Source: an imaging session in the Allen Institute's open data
# A few interneurons rise, most fall, and the circuit rings at 4 to 5 Hz

One might expect a strong image to recruit inhibition throughout the visual cortex. In this resting mouse it often did the opposite. High-contrast moving stripes, above all fast ones, lowered the activity of three quarters of the inhibitory neurons in upper primary visual cortex and drove only one in six. The driven cells fell into a quick, deep group and a slower, somewhat more selective one, and the suppression of the majority mirrored the speed preference of the quick group.

The stripes also set the circuit oscillating. On more than half of trials with slow, clearly visible stripes, inhibitory cells across the imaged column rose and fell together four to five times a second. The rhythm did not copy the stimulus, yet the stimulus tuned it: up to a point, stronger and faster stripes made it run faster. It was almost absent on a grey screen and absent when the mouse moved.

## The circuit and the experiment

Other work divides cortical inhibitory neurons into a few families. Parvalbumin (PV) cells track the summed activity of nearby excitatory neurons. Somatostatin (SST) cells respond well to large stimuli and inhibit most cell classes other than their own. VIP cells mainly inhibit SST cells and are active during locomotion (Pfeffer et al., 2013; Dipoppa et al., 2018). Further families, including neurogliaform cells, are common near the surface. Because these cells inhibit one another, exciting one family can silence another.

Here all the families were labelled together with the calcium indicator jGCaMP8s, in one male mouse nearly seven months old. Two-photon imaging at the Allen Institute followed 405 inhibitory cells about 11 times a second, in eight planes stacked under one 400 µm square of cortex. The planes lay 34 to 347 µm deep, from layer 1 to roughly the top of layer 4. Molecular identities were not available, so every assignment of a cell to a family below is a guess.

The mouse belonged to a learning study but had no task during this hour. It watched 1,092 drifting gratings, each shown for 2 s in one of eight directions, with 1 s gaps. Two blocks varied contrast from 5 to 80% at a drift rate of 1 Hz, meaning one stripe cycle per second. Two blocks varied drift rate from 1 to 15 Hz at 80% contrast. Six minutes of grey screen separated the session's halves. Stimulus times needed a 20 s shift, and the order of the stimulus labels was inferred and then checked against the responses.

The mouse moved its wheel only 5% of the time, so results refer to stillness unless stated. Response sizes are changes in fluorescence from just before each grating, as a percentage of each cell's baseline.

## Strong gratings suppress most inhibitory cells

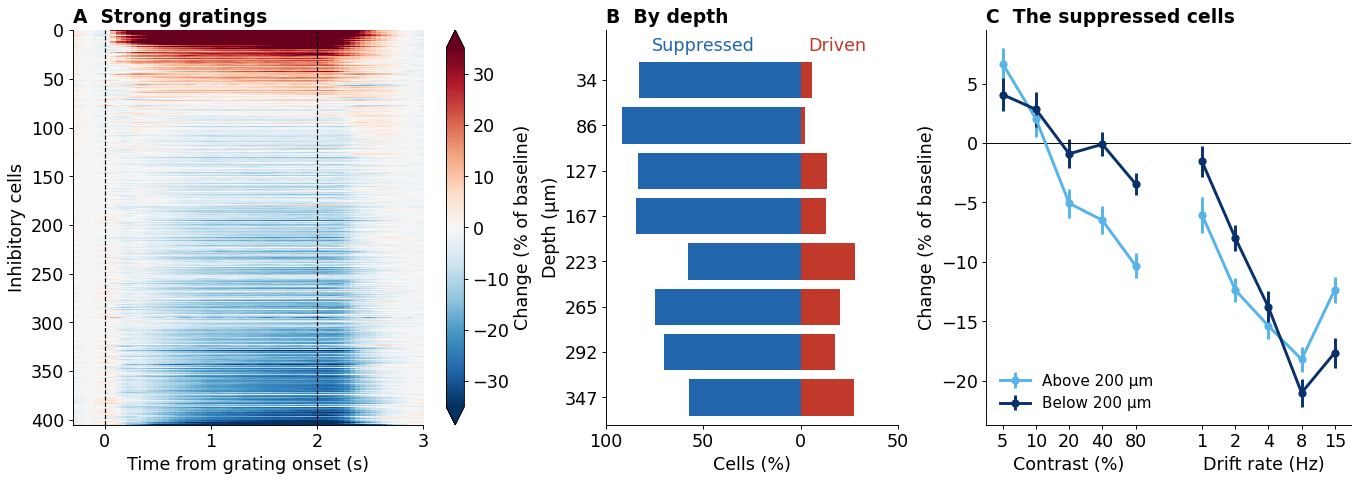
*A: responses at 80% contrast, all drift rates pooled, with cells ordered by the first half of the session and shown for the second. B: suppressed and driven cells at each depth. C: mean response of the suppressed cells, with standard errors across trials.*

Across the drift-rate blocks, 306 cells (76%) were suppressed and 65 (16%) were driven. The typical suppressed cell fell by 11% and the typical driven cell rose by 20%. Excitation was concentrated: just 20 cells supplied 65% of the summed increase. Each cell's response was nearly identical in the two halves of the session (correlation 0.97 across cells).

Suppression depended strongly on the stimulus. At 5% contrast, 119 cells rose and only 3 fell, although much of that rise may be recovery from the previous grating, since no more than 35 cells exceeded their level on blank trials. At 80% contrast, speed mattered most. Gratings drifting at 1 Hz suppressed 98 cells, while gratings at 8 Hz suppressed 303. Context also counted, for the same 1 Hz grating suppressed 165 cells in the contrast blocks.

Depth mattered too. Above 200 µm, 86% of cells were suppressed and 9% driven. Below it, the figures were 67% and 22%. Shallow cells began to fall at 20% contrast even with slow gratings. Deep cells resisted slow gratings but fell just as far when the stripes moved quickly.

The fall belongs to the cells themselves. Whether the glow of the surrounding axons and dendrites was subtracted fully or not at all, between 297 and 331 cells were suppressed. Nor is it only a fading response to the preceding grating: at 8 Hz, about 260 cells sat below their level on blank trials. Compared with the long grey period, two thirds of all cells were less active during the gratings of the drift-rate blocks, and a quarter more active.

High-contrast gratings are known to suppress VIP cells and excite SST cells (Millman et al., 2020), which could explain much of the shallow pattern. The extent of the deep suppression is the surprise. In a study of molecularly identified interneurons, PV and SST cells that responded to gratings were almost always excited (Bugeon et al., 2022). Suppressed cells are so numerous here that they probably include PV cells. Fast gratings and a resting animal may account for the difference. On the few trials with movement, the fall was about half as large.

## The driven minority contains fast cells and slow cells

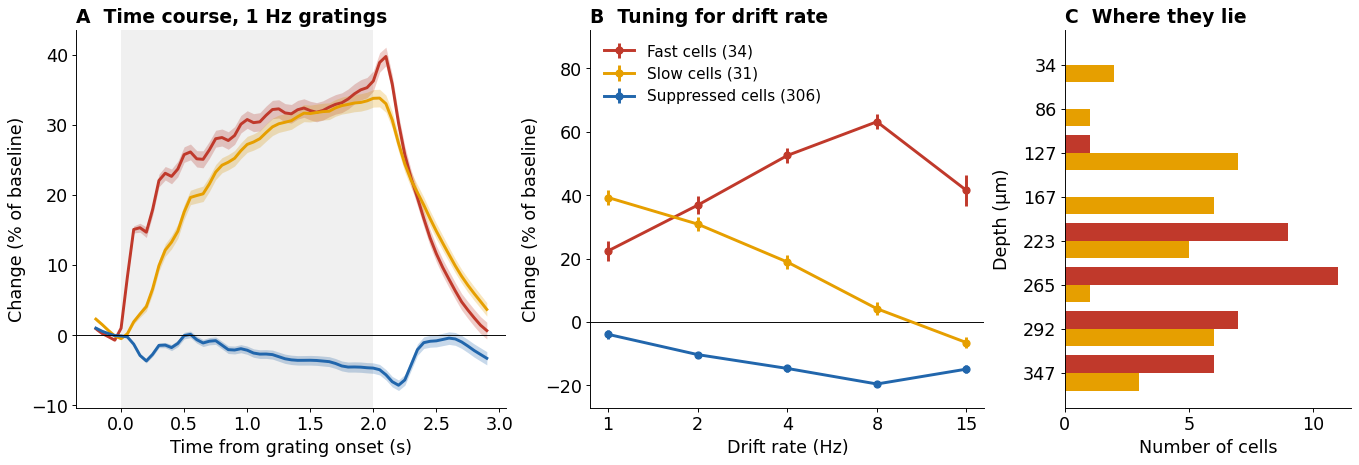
*A: time courses at 20 to 80% contrast, from trials that played no part in defining the groups. Shading marks the grating. B: tuning for drift rate. C: depths of the fast (red) and slow (orange) cells.*

The 65 driven cells disagreed about speed. Twenty-three responded best at 1 Hz and another 23 at 8 Hz, with the remaining 19 spread over the other three rates. Call the 34 cells that preferred 8 Hz to 1 Hz fast cells, and the other 31 slow cells. Fast cells rose by 22% at 1 Hz and 63% at 8 Hz. Slow cells rose by 39% at 1 Hz and only 4% at 8 Hz. Some cells were intermediate, but 59 of the 65 kept their preference between halves of the session.

This one preference predicted three other properties. The first was timing. Given the same slow grating, 31 of the 34 fast cells had responded by 100 to 150 ms, against 3 of the 31 slow cells. Fast cells reached half their final level in about 0.2 s and slow cells in 0.5 s, though the moment of onset is uncertain by about 0.1 s.

The second was position. All but one of the fast cells lay at 223 µm or deeper, whereas slow cells were divided evenly above and below 200 µm. Depth does not explain the timing, because only 3 of the 15 deep slow cells responded early.

The third, and weakest, was selectivity. On a scale from 0 for no orientation preference to 1 for a single orientation, fast cells had a median of about 0.1 and slow cells 0.3 at their preferred drift rates. For the same slow gratings the gap narrowed to 0.16 against 0.26, with much overlap. Either group as a whole still identified which of four orientations had been shown on about 97% of trials.

Slow cells behave as one would expect of SST cells that gradually accumulate input from tuned excitatory neighbours. Fast cells seem closer to the incoming visual pathway. Their speed and broad tuning suggest PV cells, but their rise while nearly everyone else falls would also fit a deep kind of SST cell.

## Suppression mirrors the speed tuning of the fast cells

The suppressed majority had the drift-rate tuning of the fast cells turned upside down. Of the 306 suppressed cells, 217 fell furthest at 8 Hz, and the group partly recovered at 15 Hz, just as the fast cells weakened. Across the 40 combinations of direction and drift rate, measured on separate trials, suppressed and fast cells correlated at −0.60, mostly because of drift rate. Suppressed and slow cells correlated at about +0.5, so slow cells are an unlikely source of the suppression by rapid motion. Contrast did not separate the two candidates: in those blocks both correlated with the suppressed cells at about −0.6.

It is tempting to conclude that fast cells inhibit the rest, but two results go against the simplest version of that idea. First, fast cells rose by about 45% both for 15 Hz gratings and for the strongest gratings of the contrast blocks, yet deep suppressed cells fell by 18% in one case and 3% in the other. Second, when an identical grating happened to drive the fast cells harder than usual, the others did not fall further. The trial-to-trial correlation between the two groups ran from −0.05 to +0.23 in the drift-rate blocks and from +0.3 to +0.5 in the contrast blocks, depending on the cells' depth and the measure used.

Shared swings in excitability could hide a direct inhibitory link. Alternatively, fast cells may quieten excitatory neurons and so withdraw the input that sustains other interneurons. Mouse cortex is known to operate in a regime where stimulating inhibitory cells can paradoxically lower inhibitory firing (Sanzeni et al., 2020). The two groups could also simply inherit opposite signals from elsewhere. Excitatory cells were not imaged, so these possibilities remain open.

## Gratings start a rhythm and set its pace

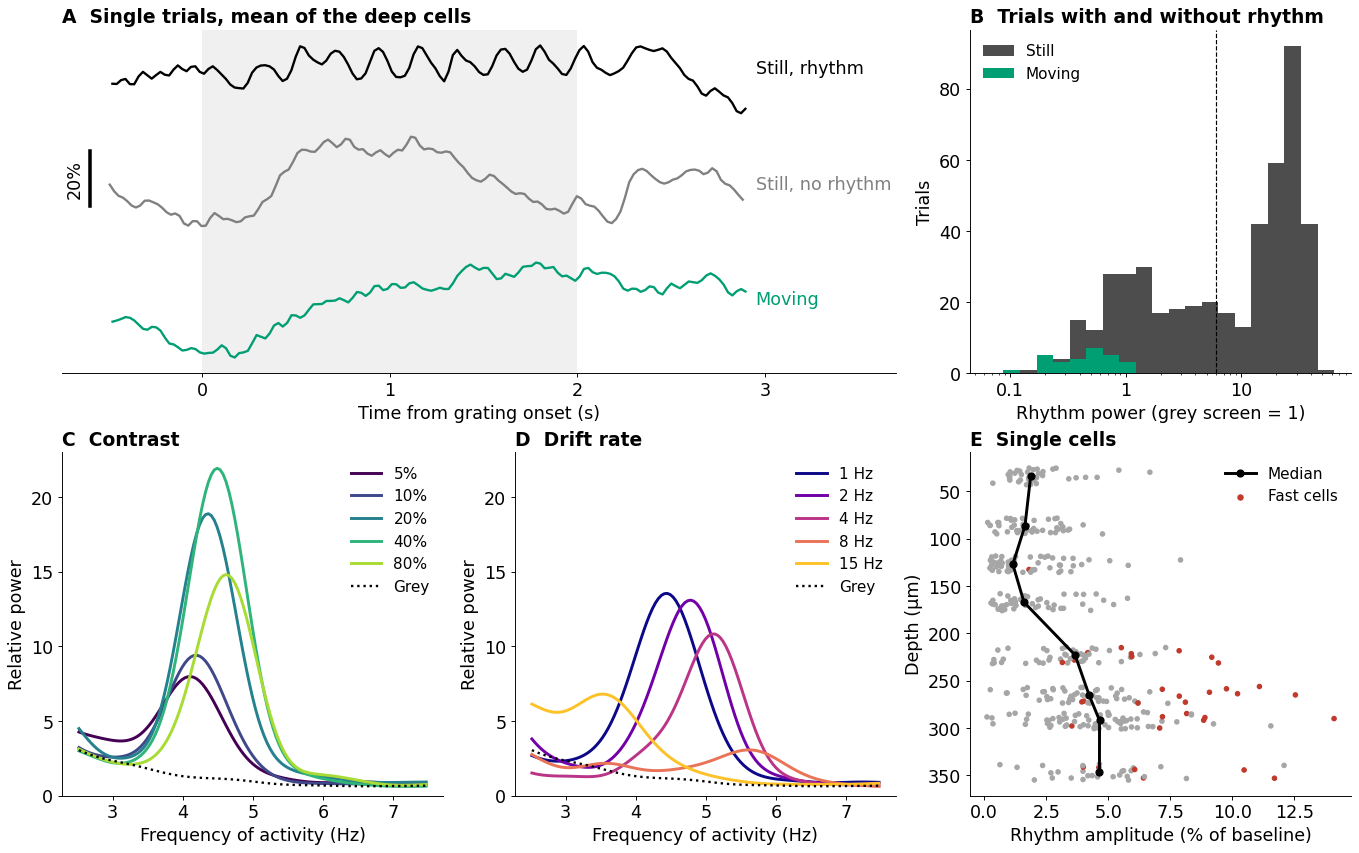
*A: three example trials. B: rhythm strength on individual trials, measured in the deep mesh of inhibitory fibres; the dashed line is the threshold for a rhythmic trial. C, D: activity spectra of the deep cell bodies. E: each cell's swing above and below its mean on rhythmic trials.*

A grating drifting once per second often made the population pulse four or five times per second, sometimes for the whole presentation. The rhythm tended to appear at full strength or hardly at all. Trials clustered around two levels, about 2 and 24 times the power found at these frequencies on a grey screen.

With 1 or 2 Hz gratings of at least 20% contrast, 266 of 463 still trials (57%) were rhythmic, meaning more than six times grey-screen power. None of 28 comparable trials with movement was rhythmic. Neither was the grey screen, apart from 2 of 177 equally long stretches. The rhythm therefore needed both a stimulus and a quiet animal, although gratings of only 5% contrast evoked it on a third of trials.

Its frequency followed the stimulus in small, orderly steps. As contrast doubled from 5% through to 80%, the peak moved from 4.1 to 4.2, 4.4, 4.5 and 4.6 Hz. In the other blocks, drift rates of 1, 2 and 4 Hz gave peaks at 4.4, 4.8 and 5.1 Hz. Both trends appeared in each half of the session. At 8 Hz the rhythm largely collapsed, leaving a small peak near 5.7 Hz, and 15 Hz gratings broke the trend with a slower bump near 3.5 Hz.

The frequency shifted with contrast while the drift rate stayed fixed, which argues against stray screen light or cells merely following the stripes. The wheel vibrated no more on rhythmic trials than on other still trials, and nearly all oscillating cells brightened in step, which brain motion would be unlikely to produce. Because the planes were scanned in quick succession, their combined signal also showed that this was a true 4 to 5 Hz rhythm and not a faster one disguised by slow sampling.

Visually evoked oscillations of 3 to 5 Hz are known from voltage recordings in mouse visual cortex (Einstein et al., 2017). They have been linked to the loop between thalamus and cortex (Nestvogel and McCormick, 2022), though their origin is debated. The pattern here suggests an oscillator that recovers sooner from each pause when its input is stronger, and that fails when input is very rapid. That mechanism is a guess.

Einstein and colleagues found the oscillation at both high and low arousal, whereas here it never accompanied movement. Familiarity built up over days is known to promote it (Gao et al., 2021). One hour of repetition did not: it appeared on 70% of suitable trials in the first contrast block and 58% in the second.

## Deep cells swing most, and direction signals survive the rhythm

Most cells took part. Even after full subtraction of the surrounding glow, 301 cells (74%) were locked to the rhythm, including 87% of those below 200 µm and 60% of those above. The median swing was 4.3% in deep cells and 1.6% in shallow ones, or about 3% and 1% after that stricter subtraction. Fast cells swung most, by 7.2%. This is what one would expect if the rhythm entered with visual input to the middle layers. Deep and shallow planes were imaged by different laser beams, which could exaggerate the step, but the two sets showed similar-sized responses to fast gratings and to movement.

Rhythmic trials were quieter overall. For identical slow gratings, the response of fast cells was about a third smaller and that of slow cells a fifth smaller. The suppressed majority fell by 8% on rhythmic trials and only 2% on the others, so suppression by slow stripes largely went with the rhythm. Suppression by fast stripes did not need it, and in the drift-rate blocks 276 cells were still suppressed on trials without it.

Information about the stimulus was barely affected. The population identified which of eight directions had been shown on 87% of held-out rhythmic trials and 90% of non-rhythmic ones, where chance is 12.5%. The rhythm seems to reduce and chop up the response while preserving which cells respond most.

## The cells most excited by movement barely oscillate

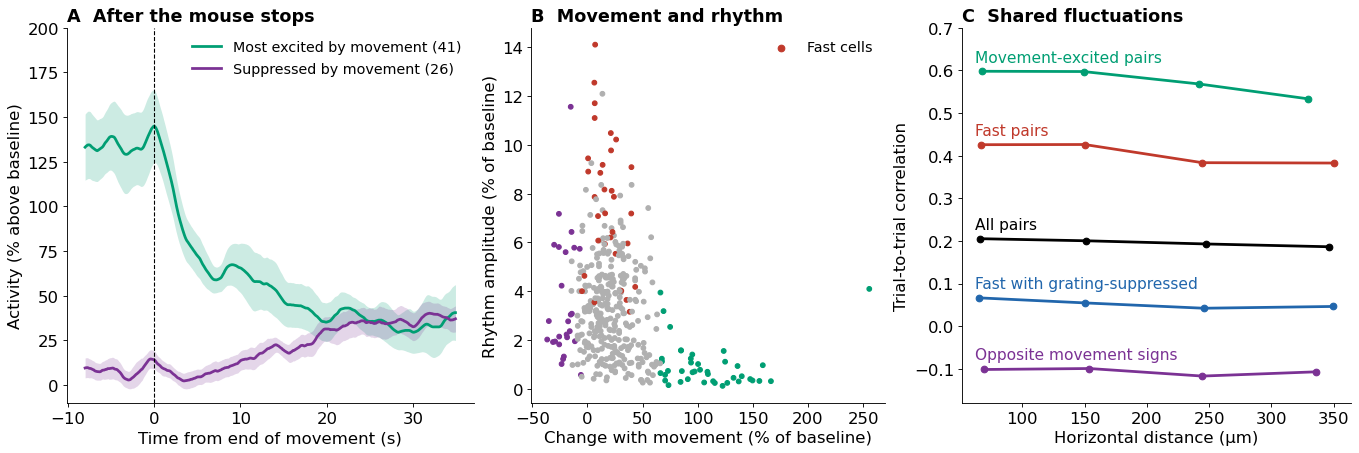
*A: activity around the ends of 11 movement bouts. B: each cell's change with movement against its rhythm amplitude, with green and purple as in A. C: correlation between cells' fluctuations over repeats of the same grating; here purple marks pairs that movement pushed in opposite directions.*

Movement raised the activity of 288 cells (71%), by a median of 29%, and most of them also joined the rhythm at rest. The most strongly recruited tenth, 41 cells, rose by about 100%. These cells hardly oscillated, whether deep or shallow: their median swing was 0.7%, against 3.2% for all other cells. Twenty-nine lay above 200 µm and 36 were suppressed by gratings. That combination suggests VIP cells or the related Sncg family, which running excites and gratings suppress (Bugeon et al., 2022). They may be governed more by arousal signals than by the circuit that oscillates, although slow calcium handling could also mask a rhythm in them. The same study reported a trade-off between activation by running and locking to resting oscillations.

Another 26 cells did the reverse, falling by a median of 21% during movement. Fifteen lay in the top three planes. They were unusually slow to return. After the mouse stopped, the movement-excited cells were halfway back to rest in about 3.5 s, whereas these cells took roughly 14 to 20 s, depending on which bouts are counted.

Such a long tail suggests a lingering neuromodulator more than ordinary synaptic inhibition. Certain VIP and neurogliaform subtypes are known to prefer rest (Bugeon et al., 2022) and are plausible candidates. This finding is less secure than the others. Bouts were few, blood flow can also dim fluorescence slowly, and only 19 of the 26 cells fell when the surrounding glow was left in.

## Cells fluctuate with their own kind, near or far

These interneurons were rarely silent for long. On the grey screen the median cell produced roughly ten distinct calcium transients a minute, each about 0.9 s wide and 54% high, though the count depends on how small a rise is accepted. This ongoing activity is what gives a grating something to suppress.

Their fluctuations were widely shared, and horizontal distance hardly mattered. Over repeats of the same grating, pairs less than 100 µm apart correlated at 0.21 and pairs more than 300 µm apart at 0.19. Neighbours were no more alike in their tuning than distant cells. Depth had a modest effect, with correlations falling from 0.24 within a plane to 0.17 across more than 150 µm.

Functional group mattered far more. Fast cells more than 200 µm apart still correlated at 0.38, while a fast cell and a suppressed cell within 100 µm of each other correlated at only 0.07. Distant pairs of movement-excited cells correlated at 0.56 even while the mouse was still, probably reflecting small fidgets and changes in alertness. Slow cells, at 0.19, were no more cohesive than the population at large, which fits their more individual tuning.

The likely explanation is that some kinds of interneuron share inputs spanning the whole imaged patch, so that several inhibitory networks occupy the same tissue and follow different signals. All of this comes from one hour in one mostly stationary mouse, without a measure of pupil size. The proportions describe a resting cortex, and may well differ in an animal that is running or using the stripes to earn a reward.

